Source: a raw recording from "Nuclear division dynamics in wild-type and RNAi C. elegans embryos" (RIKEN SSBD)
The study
A collection of 3D time-lapse DIC recordings of early C. elegans embryos, either wild type or with one gene silenced by RNAi, made to measure nuclear division dynamics.

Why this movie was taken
It is one recording of many, not chosen for what it shows, and may be uneventful. It films one embryo after RNAi of let-754 (C29E4.8). The set also has another let-754 RNAi recording and wild-type (N2) recordings. Imaging is label-free DIC: no fluorescent marker, and grey levels reflect optical relief, not a molecule. The six panels (three across, two down, in reading order) are focal planes of the same embryo 3.5 µm apart, not a projection, so a nucleus can pass from one panel to the next and should not be counted twice. Scale 0.158 µm per pixel. 174 frames, 40 s apart, 0 to 115.3 min from the start of recording; time since fertilisation is not recorded. Anterior is not marked. Each frame was shrunk and divided by its median brightness, so overall brightness changes are not informative. 98 frames are missing and black, leaving about 76 usable; black gaps are not events, and divisions may fall inside them.

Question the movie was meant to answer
When and where do nuclei divide in an early embryo after let-754 RNAi, and does this differ from wild type?

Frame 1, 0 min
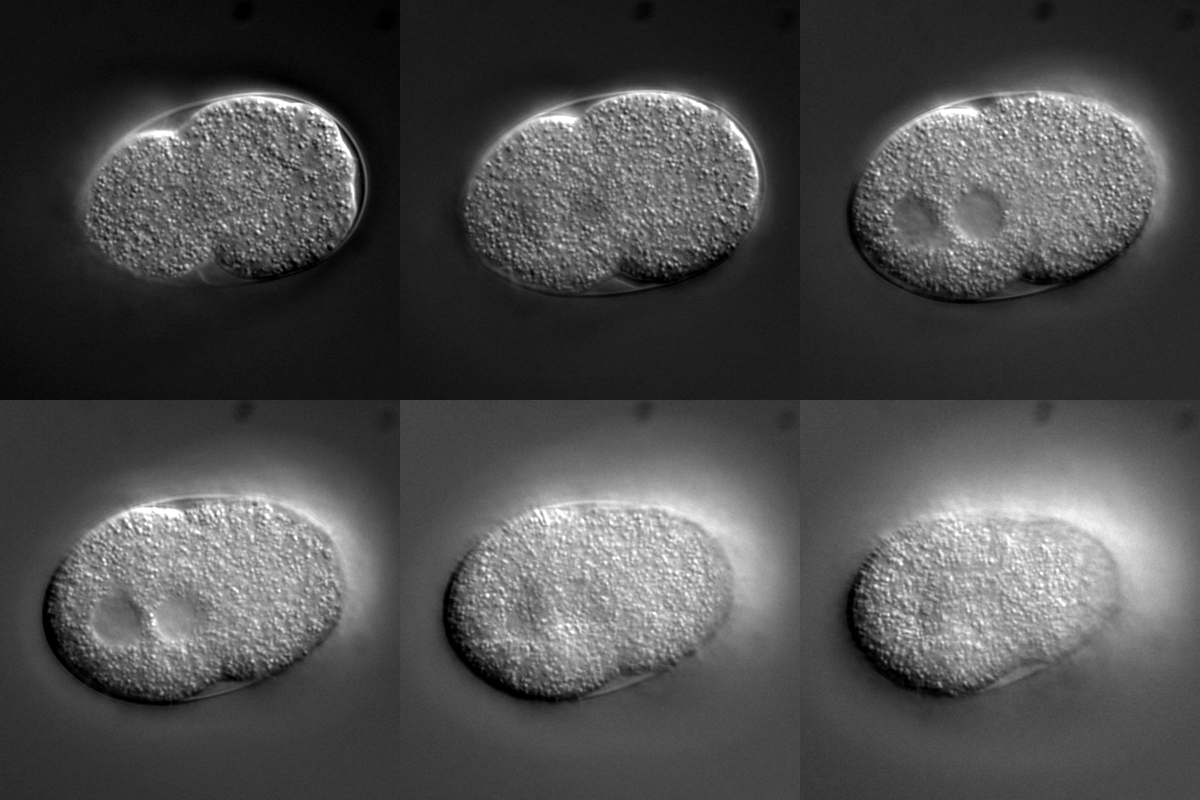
The system is a one-cell *C. elegans* zygote in its eggshell, still in first interphase or early prophase, with its two parental genomes in separate pronuclei. Normally the sperm brings in centrosomes and sets the posterior pole. Actomyosin then flows toward the anterior and pinches a transient pseudocleavage furrow, while dynein draws the oocyte pronucleus along sperm-aster microtubules to meet the sperm pronucleus. The pair then centres and rotates, and the spindle shifts posteriorly to give a larger AB and a smaller P1 cell.

Here two smooth, granule-free discs, the pronuclei, lie side by side in the middle planes, a narrow strip of cytoplasm between them. They sit in one half of a cell still deeply indented on both sides. With no second nucleus-containing compartment and continuous cytoplasm across the waist, the indentation fits pseudocleavage better than cytokinesis. Because pronuclei normally meet posteriorly, their end is probably the posterior.

let-754 encodes an adenylate kinase, which interconverts ATP, ADP and AMP. Its loss could plausibly slow energy-demanding steps such as spindle work, cytokinesis or the cell cycle. The recording tests whether division timing and position change. So far, polarisation and pronuclear migration appear to have proceeded, and nothing is clearly abnormal.

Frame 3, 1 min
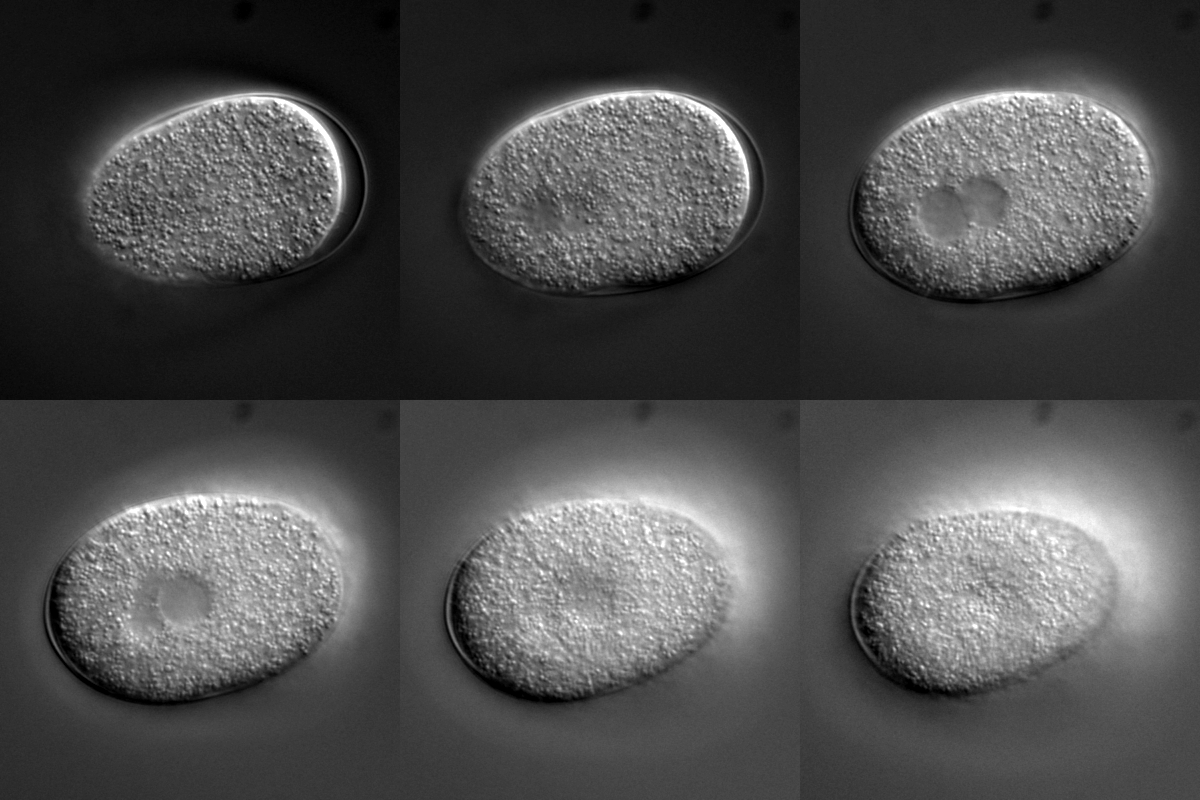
The zygote has ended pseudocleavage, and its pronuclei have met. In about a minute the indentations on both sides have vanished and the cell is a smooth ovoid with no membrane across it. This confirms a pseudocleavage furrow, since a completed cytokinesis would have left two cells. The pole away from the pronuclei has also lost its ruffles and now curves smoothly, with a gap beneath the eggshell. Probably cortical actomyosin contractility and flow have fallen; in wild type, ruffling is anterior and relaxes around pronuclear meeting, so this supports the earlier polarity guess.

The strip of cytoplasm between the pronuclei is gone. The one nearer the presumed posterior pole has moved most, and the touching pair has shifted toward the cell centre, which suggests that centration is under way, probably by dynein pulling on microtubules of the sperm asters. Both pronuclei remain distinct, so nuclear envelope breakdown is not evident. These ATP-dependent steps still work after let-754 RNAi.

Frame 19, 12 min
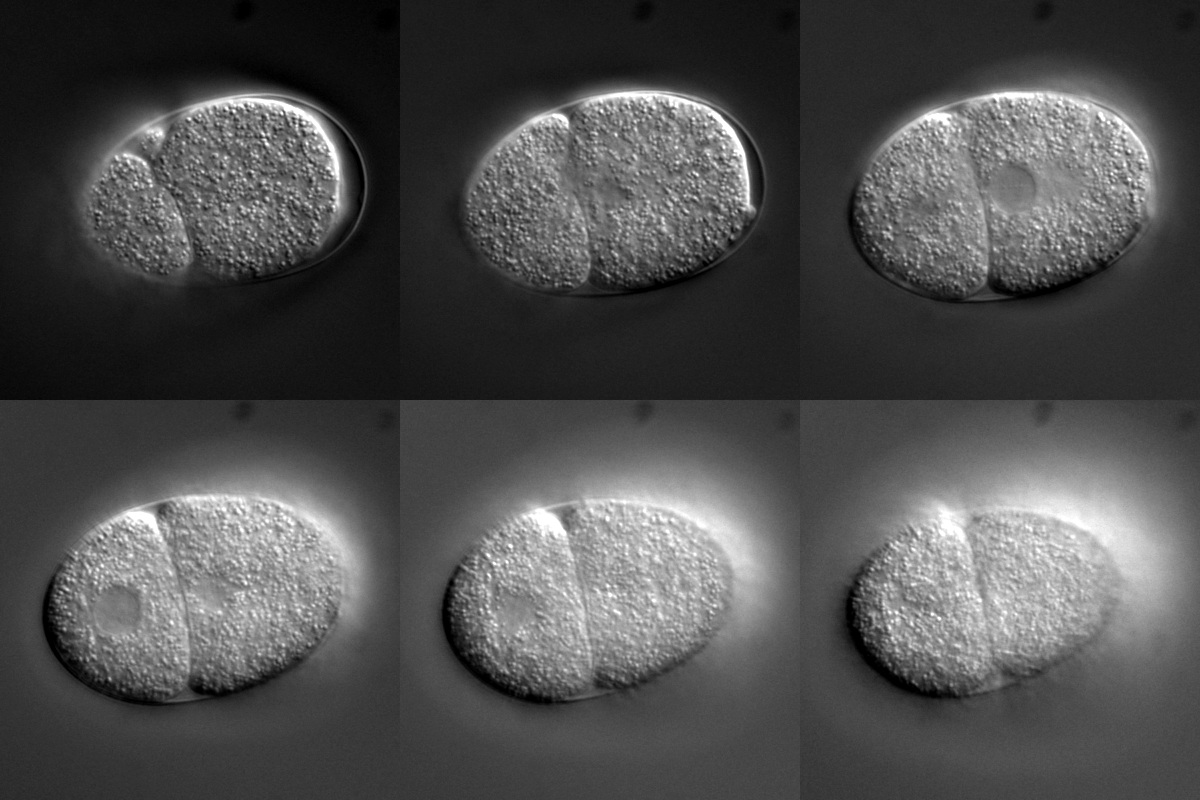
The zygote has completed its first mitosis and divided unequally into two cells, each now back in interphase with its own nucleus. By 3 min the joined pronuclei have reached the cell centre. By 6-7 min both have gone, and a granule-free band with clearer ends lies along the long axis. This is the spindle, with asters excluding yolk granules, so envelope breakdown and spindle alignment have already happened; its clear end toward the presumed posterior pole lies closer to the cortex than the other.

At 8 min cytokinesis is under way. Furrows cut in from both sides, a membrane already crosses the deepest plane, and the clear zones at the spindle ends have moved apart, so the cell is in late anaphase.

By 12 min a membrane crosses every plane, and a round, smooth nucleus has re-formed on each side, in neighbouring planes. The cell at the presumed posterior end is smaller, confirming the axis: it is P1 and the larger cell AB. Known cortical dynein pulling, stronger posteriorly, probably displaced the spindle and hence the furrow.

From pronuclear meeting to furrowing took about 7-8 min, as in a wild-type recording of this set, so let-754 RNAi has not visibly slowed this division. Residual adenylate kinase or maternal ATP stores could explain that.

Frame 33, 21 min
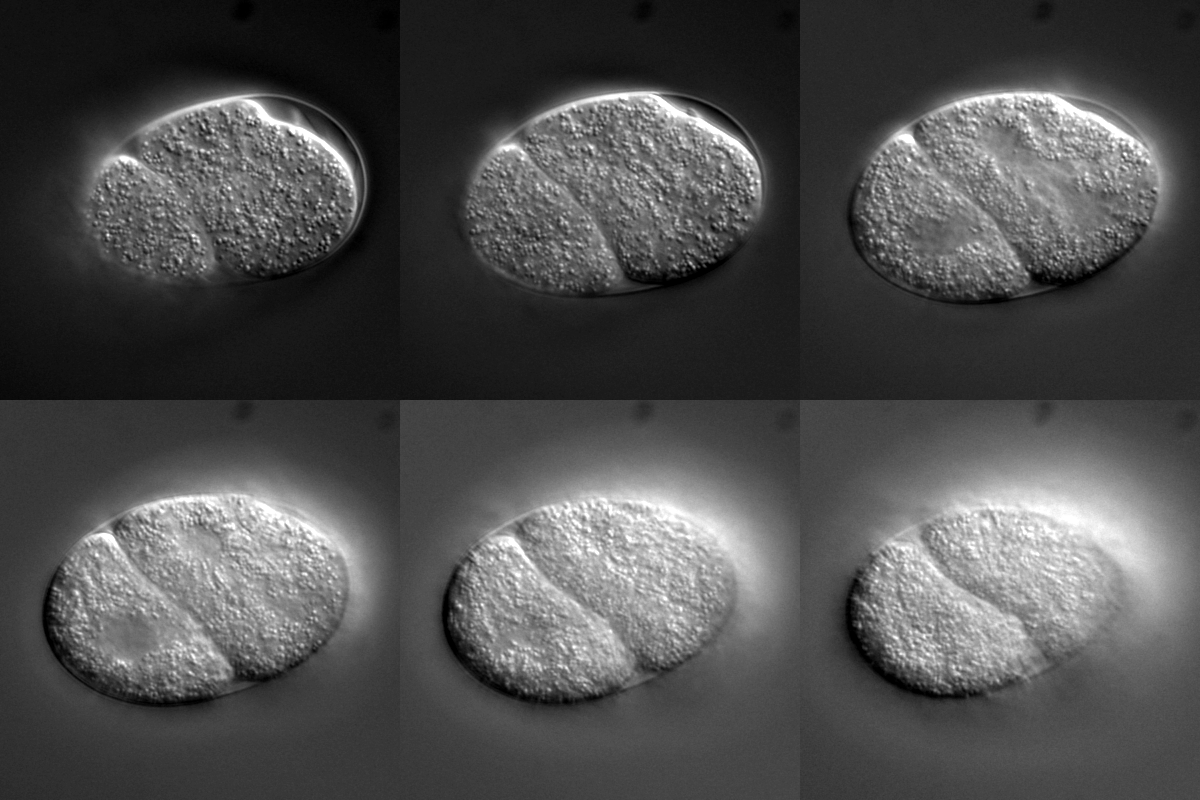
AB has entered mitosis ahead of P1 and, by 21 min, is probably in anaphase. Both nuclei enlarged after 12 min, and AB's moved from beside P1 to its cell's centre by 18 min. At 20 min AB's nucleus had lost its sharp outline while P1's stayed round, so AB probably broke down its envelope first. This asynchrony is normal; in wild type it reflects unequal mitotic regulators and stronger checkpoint delay in P1.

AB now holds two separated clear zones, probably asters, joined by a streaky region. AB has lengthened along this oblique axis, its boundary with P1 tilting sharply. Probably the elongating transverse spindle skewed within the tight eggshell, which normally establishes the dorsal-ventral axis; the AB end leaning posteriorly would become ABp. A dent in AB's anterior surface may be early furrowing, but no partition is visible. P1's nucleus has blurred, suggesting mitotic entry. Order and geometry still resemble wild type.

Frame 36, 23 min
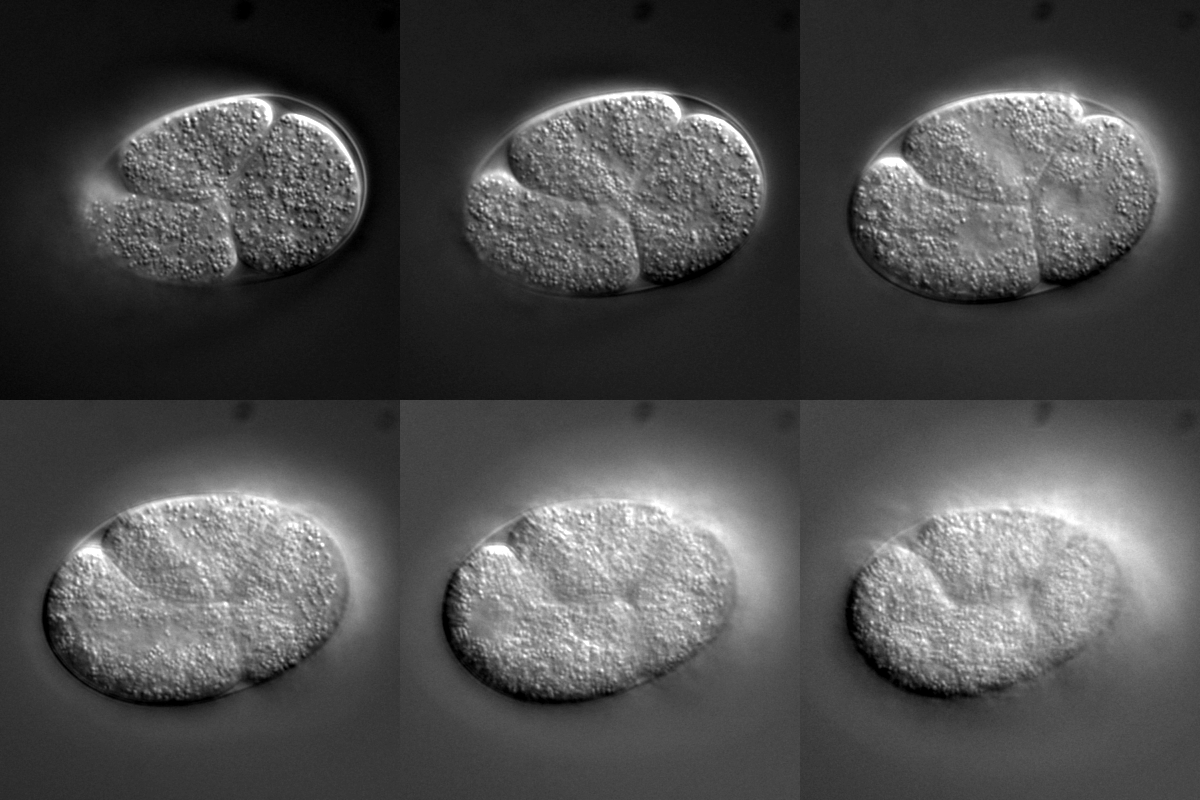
AB has completed, or nearly completed, cytokinesis while P1 is in mitosis, so the embryo is passing through its three-cell stage. A partition now runs from the former surface dent to the P1 boundary, confirming that the dent was an early furrow. Its closure is less certain in the deeper planes. Behind it, a contractile actomyosin ring, placed by the anaphase spindle, has probably closed within about two minutes. The daughters are ABa at the anterior end and ABp above P1, each with an ill-defined clear area; sharply bounded nuclei are not yet evident.

P1 has lost its nuclear outline and stretched beneath ABp to reach ABa. Clear zones near its two ends, in different planes, with a paler band between, suggest a spindle along the long axis, tilted in depth, probably near anaphase. No P1 furrow is visible. The AB lead and the perpendicular spindle axes match wild type, so let-754 RNAi still shows no obvious defect.

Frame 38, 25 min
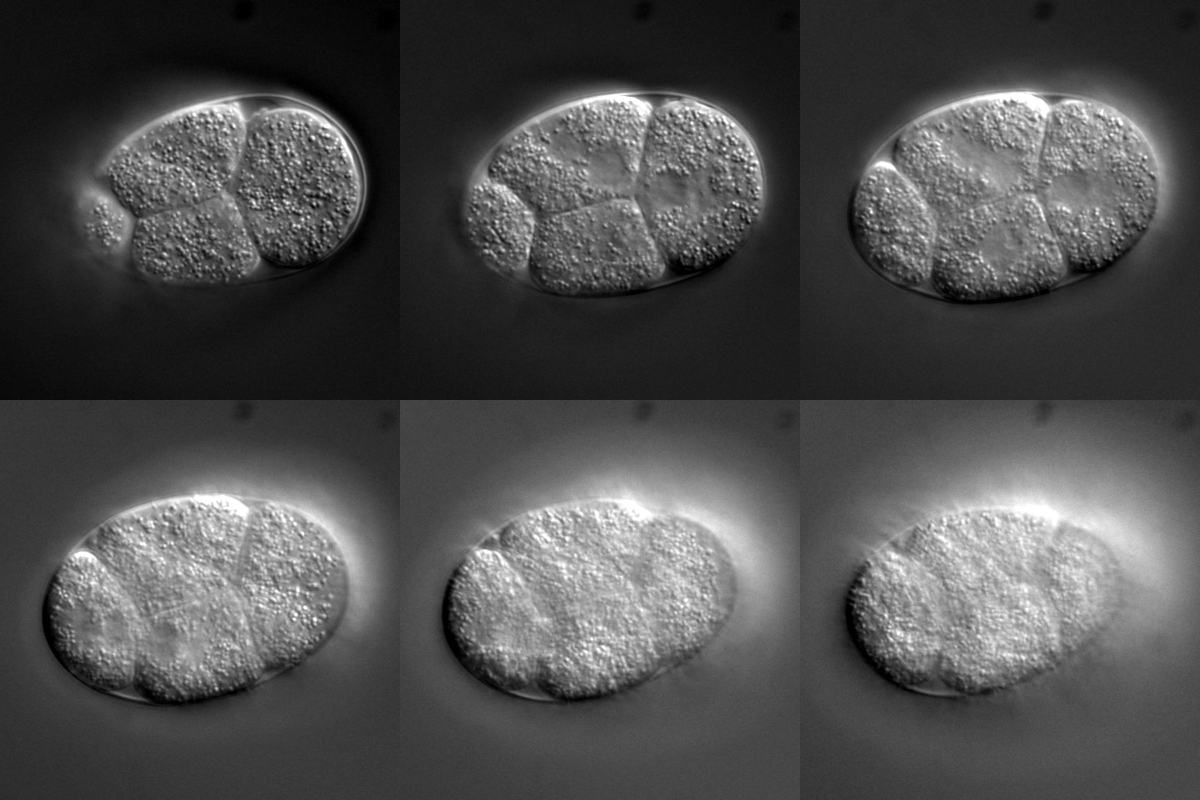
P1 has divided unequally into EMS and the smaller, posterior P2, giving the four-cell embryo. Within about a minute of the last note, a partition crossed P1 in the shallower planes; by 25 min it is also traceable deeper. P1 was therefore at or past anaphase at 23 min. Known PAR polarity displaces its spindle posteriorly, which probably explains the unequal cut. P1 followed AB by roughly two minutes, a lag close to wild type.

The cells are also settling together. The surface notch between ABa and ABp has shrunk, and EMS's boundary with ABp, briefly domed, has straightened, probably as mitotic cortical tension falls and cadherin contacts spread. ABa and ABp hold rounder, smooth areas flanking their shared boundary, consistent with nuclei re-forming; EMS and P2 have vaguer clear zones.

P2 touches ABp and EMS but not ABa, the contacts that in wild type allow Notch signalling to ABp and Wnt signalling to EMS. Signalling itself is not visible, but let-754 RNAi has not disturbed this layout.

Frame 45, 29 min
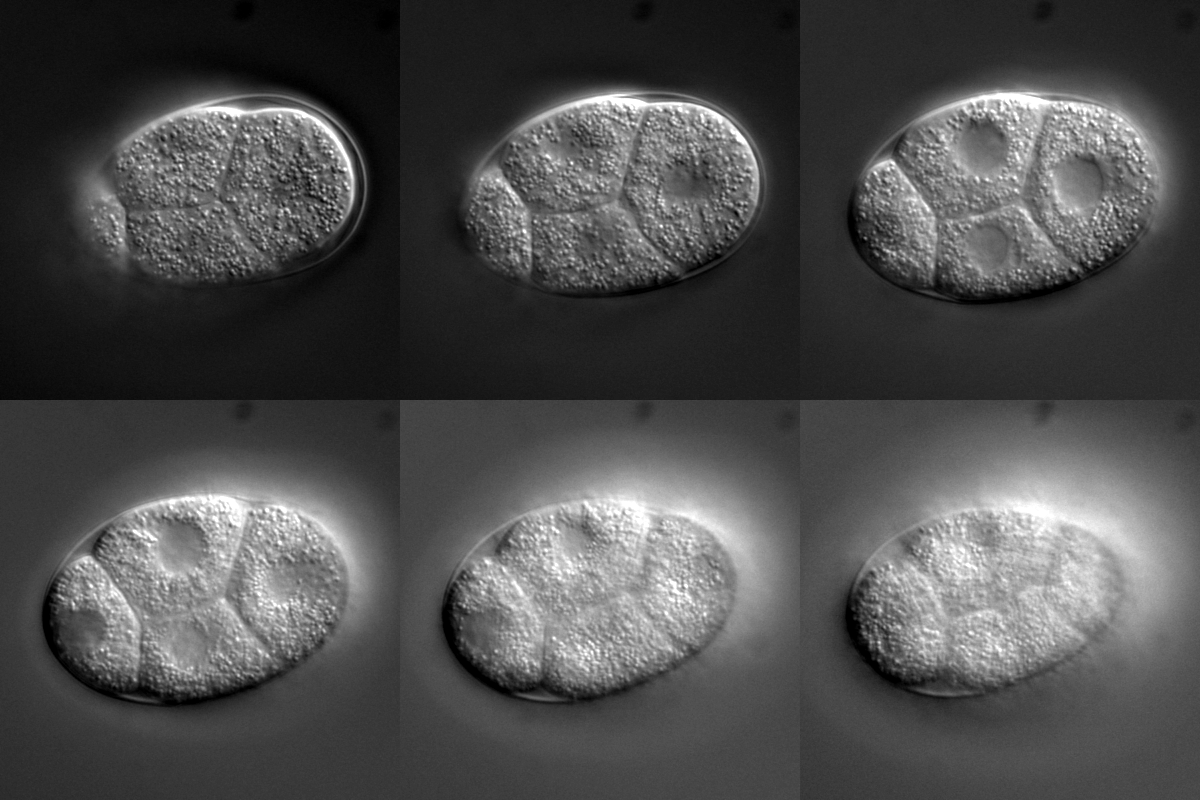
The four-cell embryo has entered interphase: all four cells have rebuilt their nuclei, and these are swelling. ABa and ABp already have smooth, granule-free discs at 26 min, while EMS and P2 show smaller ones in the next plane, as expected if P1's daughters left mitosis later. By 29 min the nuclei have grown, and those of ABa and ABp look larger than P2's. Growth probably reflects import through re-formed pores while DNA replicates, since these early cycles normally lack gap phases. ABp's nucleus has also moved from beside the ABa boundary toward its cell's centre, probably by centrosomal microtubules and dynein.

The cells keep flattening together. The ventral notch between ABa and EMS has closed, and EMS has spread forward beneath ABa along a now slanted contact, probably through cadherin adhesion and relaxed cortical tension.

No nucleus has begun the next mitosis. Nuclear rebuilding and growth therefore still proceed after let-754 RNAi, without an obvious delay.

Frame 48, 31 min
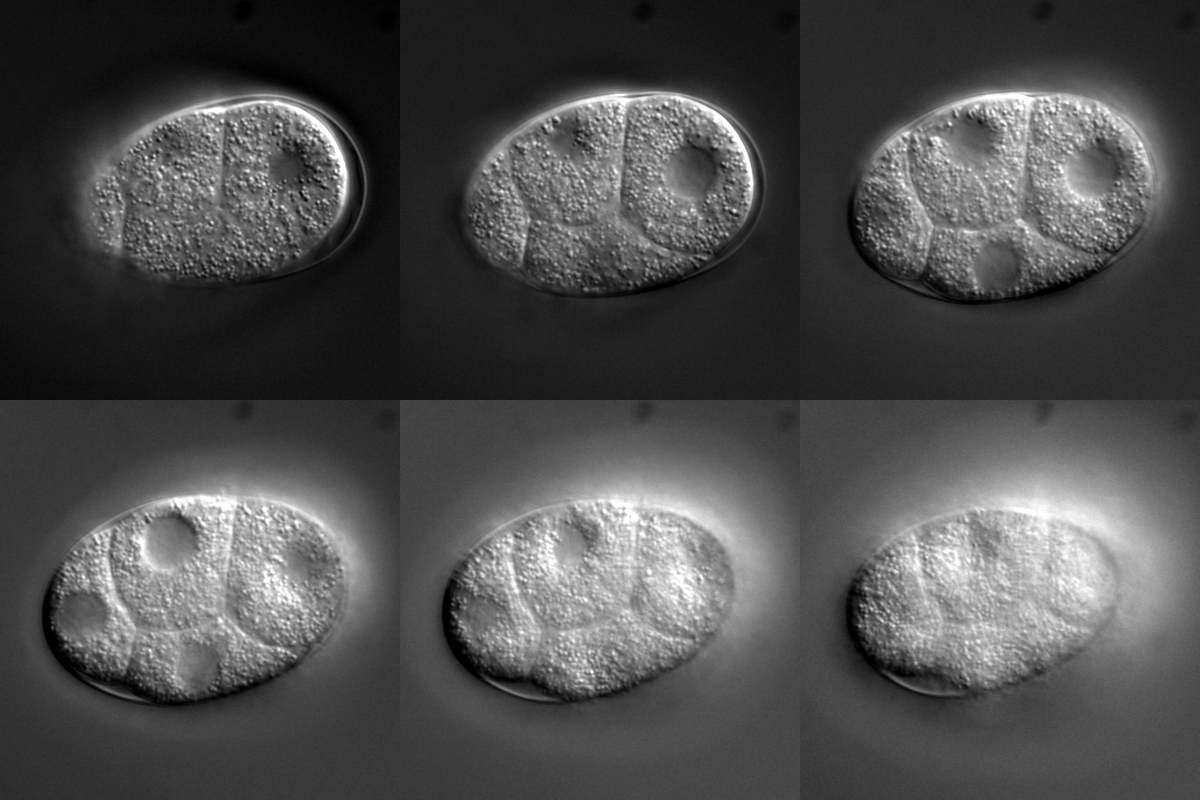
The embryo remains at four cells, in late interphase or possibly early prophase, while ABa and ABp round up against their flatter neighbours. Their nuclei are still sharply outlined and granule-free, as are those of EMS and P2, so no envelope has visibly broken down.

Shape changes most between 30 and 31 min. ABp's boundary with EMS flattens and in deeper planes bows toward EMS, ABa's ventral side curves outward, and EMS is pressed into a broader, flatter ventral cell. P2 wraps farther dorsally along ABp, while a ventral notch opens between P2 and EMS. Probably the two AB cells are raising cortical actomyosin tension ahead of mitosis, which redistributes their neighbours within the rigid eggshell.

ABa's nucleus becomes clearer in shallower planes and ABp's in deeper ones. Microtubule-driven positioning could do this, but a slight rotation of the embryo could contribute. Nothing here yet distinguishes let-754 RNAi from wild type.

